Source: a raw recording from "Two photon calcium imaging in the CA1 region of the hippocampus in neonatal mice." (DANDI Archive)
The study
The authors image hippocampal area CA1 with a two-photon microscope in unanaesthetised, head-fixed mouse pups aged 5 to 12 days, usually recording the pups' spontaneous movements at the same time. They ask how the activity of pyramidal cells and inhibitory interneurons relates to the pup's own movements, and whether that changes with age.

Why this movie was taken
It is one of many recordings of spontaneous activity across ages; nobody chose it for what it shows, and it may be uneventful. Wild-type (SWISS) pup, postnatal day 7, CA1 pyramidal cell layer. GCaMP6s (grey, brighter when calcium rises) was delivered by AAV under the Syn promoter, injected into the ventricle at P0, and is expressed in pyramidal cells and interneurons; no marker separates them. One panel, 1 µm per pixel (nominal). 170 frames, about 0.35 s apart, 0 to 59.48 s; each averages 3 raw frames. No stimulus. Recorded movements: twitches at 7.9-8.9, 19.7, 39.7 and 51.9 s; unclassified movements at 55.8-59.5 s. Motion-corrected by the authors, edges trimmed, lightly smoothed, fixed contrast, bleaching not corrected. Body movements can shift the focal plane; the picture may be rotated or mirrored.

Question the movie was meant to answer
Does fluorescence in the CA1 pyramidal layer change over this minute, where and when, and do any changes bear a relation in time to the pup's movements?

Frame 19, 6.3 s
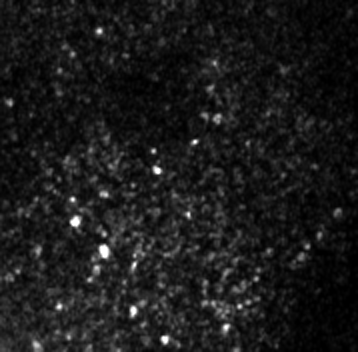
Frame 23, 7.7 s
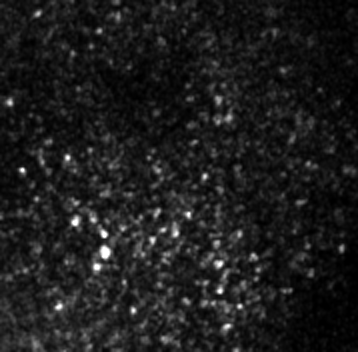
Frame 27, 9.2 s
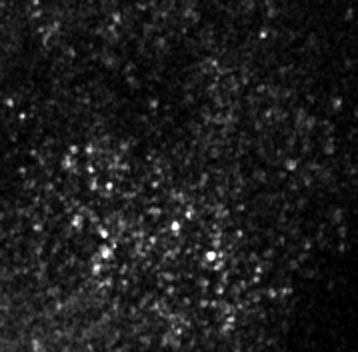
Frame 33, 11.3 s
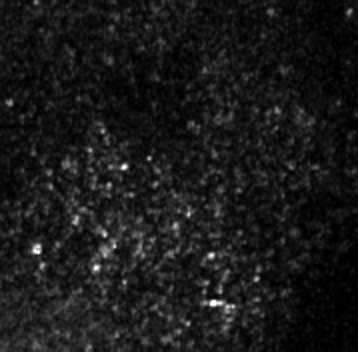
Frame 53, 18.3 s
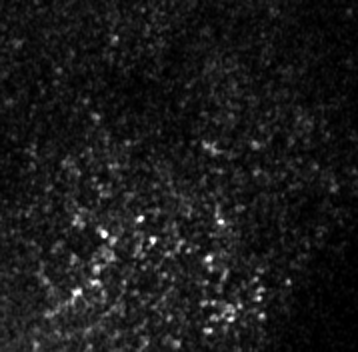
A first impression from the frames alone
Every twitch falls inside CA1 activity that began about 2 s or more earlier. Seen: collective activity starts near 6, 17.8, 34.8 and 43 s, and the twitches follow at 7.9, 19.7, 39.7 and 51.9 s. The burst at 31.7 s has no scored movement. Established: at this age feedback from movement is usually described as driving CA1, which predicts the opposite order. Inference: a slow shared state, such as a sleep or arousal fluctuation, may raise CA1 excitability and twitch probability together, or small unscored movements may start the bursts. A motor copy tied to twitch onset fits a lead of seconds less well. Activity is raised for nearly half the minute, so four twitches cannot exclude chance.

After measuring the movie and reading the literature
Hippocampus often already active when pup twitches
In one minute from a 7-day-old mouse pup, hippocampal cells were already firing together about two seconds or more before three of four scored twitches (one to four of four, depending on the threshold), but bursts were not followed by twitches more often than chance and five other recordings did not repeat it.

Two tests that the claim needs went against it. Bursts found blind to movement were followed by a twitch within 5 s in 2 of 5 cases, as expected from shifted twitch times (1.7). And 0 of 5 other movies show raised activity before movement as a group. The tests that would separate causes, EMG, sleep scoring and whisker video, cannot be run.

At postnatal day 7 movement is generally held to drive CA1: limbs twitch, sensation returns, pyramidal cells fire. The first reader saw the opposite order. In the pixels, counting only new brightenings of 492 spots, collective activity begins at 5.6-6.0 and 17.6 s, 2.1-2.3 s before the twitches at 7.9 and 19.7 s. Before 51.9 s it builds from about 43 s, steeply from 49 s. The 39.7 s twitch sits at the end of a weak, broken run. So 3 of 4 twitches fall at least 1.9 s into activity at the middle threshold, 4 of 4 at a looser and 1 of 4 at a stricter one (p 0.06, 0.02, 0.39). In the other movies it is 1 of 14, and 0 of 11 in the other P7 wild-type pup. The burst at 31-32 s has no scored movement.

One measurement stays in favour: in the 2 s before these twitches onsets run at twice the shifted control, and no shift equals it. The excess is confined to those 2 s; it is absent from 4 to 2 s before. It is not a timing or motion artefact: line tearing places three twitches within about half a second of the record, none marks a burst start, and dropping torn frames changes nothing. Averaging blurs only 0.35 s. The excerpt, 4% of the recording, could however be an unrepresentative minute.

By inference, frequent ordinary bursts overlapping four twitches is the most likely account. Close behind are movements that were not scored: paw piezos miss whiskers and other body parts, the authors say as much, and strong tearing at 53.1-53.8 s has no score of its own. Yet no tearing accompanies burst starts, though the 39.7 s twitch shows that this check misses small movements. A shared sleep or arousal state is possible but untested. A motor copy is unlikely. Fresh onsets at 20.4 and 52.4-53.1 s may be feedback, but fall on torn frames, and the mean rate after twitches is not raised beyond chance (p=0.15).

The nearest paper is the source, PMC9363116. It reports that P7 movements are on average followed by activity (60% after onset), and a build-up about 1 s before movement at P12, with the same state explanation. What is left as new is one unreplicated P7 minute.

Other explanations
1) Unscored movements start the bursts and the scored twitches come late in bouts, about 33%. For: piezos on two or three paws, or side cameras; the authors say undetected movements such as whisking could contribute; the tearing at 53.1-53.8 s has no score. Against: no tearing at any of eight burst starts checked, though the 39.7 s twitch shows that this check misses small movements. The needed test (EMG, whisker and limb video) cannot be run here.
2) Slow shared sleep or arousal state raising CA1 activity and twitches, about 18%. For: slow rise 43-51 s. Against: no rise at 3 to 2 s or 4 to 2 s before twitches on average; bursts not followed by more twitches; 0 of 11 in the other P7 wild-type pup. No sleep score exists for this clip.
3) Motor copy or CA1 driving the twitch, about 2%: lead too long and varied; burst at 31.7 s without twitch.
4) Timing offset or image artefact, about 5%: tearing ties the record to the image within about 0.5 s, dropping torn frames changes nothing (2.52 against 2.55%), and a 0.35 s frame average cannot make a 2 s lead.
Feedback adding a later wave at 20.4 and 52.4-53.1 s fits any of these and is not established.

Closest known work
PMC9363116 (opened), nearest: same data set; pre-movement build-up with the same candidate causes, but at P12 and about 1 s; at P7 it reports activity after movement on average. Left as new: only one P7 minute with a longer lead, unreplicated.
PMC10217913 (opened, passages): somatosensory stimulation evokes early sharp waves in about 33% of trials in neonatal rats; supports feedback; no lead reported in those passages.
PMC11082381 (opened, passages): entorhinal potentials and early sharp waves triggered by myoclonic movements; offers a septal route active during startles.
PMC9762703 (opened, passages): two-photon CA1 bursts in developing mice; states that sharp waves frequently follow twitches.
PMC6281370 (abstract only): corollary discharge in week-old rats peaks sharply around twitch onset.
PMC2645543 (Karlsson 2006, startles and sharp waves): not in the open collection, not read.

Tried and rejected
Indicator decay: onsets only were counted. Clock offset and drift: checks. Torn frames making false events: dropping them leaves the pre-twitch rate. Excerpting: the clip is 510 of 12500 raw frames, and in all six clips a movement starts at about 7.8 s, so clips were probably cut around a movement; dropping the 7.9 s twitch leaves p about 0.03, but the excerpt limits us to four twitches and could by itself give an unrepresentative minute. Averaging of 3 raw frames blurs 0.35 s only; there is no projection. Same cells re-lit after the twitch: overlap at or below chance (10 against 11, 3 against 6, 1 against 1, 11 against 19), not interpreted because a second rise in a bright cell is hard to detect. The tearing measure is noisy in most other movies and was used only in the main one. Spots are automatic, not the authors' cells. P values are not corrected for the several windows and rules tried.

